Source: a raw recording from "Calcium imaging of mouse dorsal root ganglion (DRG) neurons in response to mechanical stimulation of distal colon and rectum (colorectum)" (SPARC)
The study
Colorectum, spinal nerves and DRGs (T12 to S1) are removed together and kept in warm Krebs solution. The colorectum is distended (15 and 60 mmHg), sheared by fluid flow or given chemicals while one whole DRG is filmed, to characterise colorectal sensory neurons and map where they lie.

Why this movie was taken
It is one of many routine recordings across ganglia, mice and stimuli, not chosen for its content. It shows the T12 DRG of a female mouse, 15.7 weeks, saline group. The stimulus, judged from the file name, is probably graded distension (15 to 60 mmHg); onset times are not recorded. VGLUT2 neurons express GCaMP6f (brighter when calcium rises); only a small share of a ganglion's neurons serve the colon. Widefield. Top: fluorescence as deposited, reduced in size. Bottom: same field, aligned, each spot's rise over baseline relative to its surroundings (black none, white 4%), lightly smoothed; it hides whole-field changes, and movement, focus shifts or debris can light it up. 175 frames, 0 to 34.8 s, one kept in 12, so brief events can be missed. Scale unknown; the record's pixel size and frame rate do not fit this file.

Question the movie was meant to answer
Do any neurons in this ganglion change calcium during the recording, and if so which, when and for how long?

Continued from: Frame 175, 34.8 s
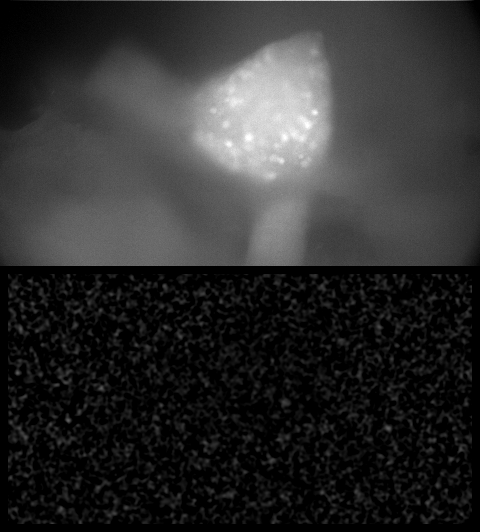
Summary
This T12 ganglion holds sensory somata that receive almost no synapses, so a calcium rise mostly reports spikes arriving from the cell's own axon. Voltage-gated channels admit calcium with each spike, clearance removes it, and GCaMP6f follows the balance.

One neuron, near the narrow pole, changes strongly. Its calcium climbs from about 1.8 s to a peak near 6.8 s (3.3% in the rise map, about 6% in its own fluorescence), falls to 0.6% by 10.4 s, rises again to about 2% from 12 to 14.4 s, and returns to baseline by 17.4 s. Spiking probably rose and slowed twice, then stopped or became too sparse to detect. No third wave is seen through 34.8 s.

A second cell, on the flank toward the sharper trunk, gives repeated weak rises: about 1.5% at 2.0 s, then 0.5 to 0.9% near 16, 21, 23, 26, 31.5 and 33 s. An interior cell rises once, to 0.8% at 21.8 s. One bright soma creeps up by under 1% without bursts, probably through drift or uneven bleaching. An edge disturbance from about 31.2 to 32.6 s was movement or drifting material. Most visible neurons stayed at baseline.

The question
Partly answered. Yes: one neuron changes calcium for certain, in two waves of about 8 s and 6 s (roughly 2 to 10 s and 11 to 17 s). The frames at 6.4, 8.0 and 13.0 s show it high, 10.4 s shows the low between waves, and 17.4, 18.0 and 21.4 s show it at rest. A second cell probably fires in short runs of 0.5 to 3 s throughout the recording, seen best at 2.0, 23.2 and 26.0 s. A third, at 21.8 s, is only possible. Brief, small or deep responses could be missed, and the durations depend on a frame rate that is not certain. The movie does not show whether colorectal distension drove any of them: stimulus times are missing, and no cell is identified as colonic. Earlier work on lumbosacral ganglia used pressure steps of 5 s each (PMC6513768), but nothing here shows when such steps occurred.

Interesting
1. The most active neuron fired in two waves, then fell silent for about 17 s. In a companion recording of this same ganglion during mucosal shear, it shows no rise. A stretch-sensitive, shear-insensitive ending would behave this way, but so would spontaneous bursting that happened to miss the second recording. The waves are fairly certain, their cause is not. Synchronised pressure recording, repeated distensions, and cutting the colonic nerve supply would separate these.

2. The weak flank cell and the interior cell are also active in the shear recording, the first twice within its first 4 s and the second from about 29 to 34 s. That makes them more credible as neurons and favours firing that is not specific to distension. Recording with no stimulus would show whether they are spontaneously active.

3. The active somata were not the conspicuously bright ones, and the bright soma's slow creep appears in the shear recording too. Resting brightness may therefore reflect indicator level, resting calcium or damage more than firing. Few active cells make this tentative. Stimulating the nerve electrically and adding a viability dye would show whether bright cells can respond.

4. A fainter glow toward the edge rose and fell with both waves. Light spreading from the soma is the most plausible source, with its coiled initial axon or a co-active neighbour less likely. Two-photon imaging would settle it.

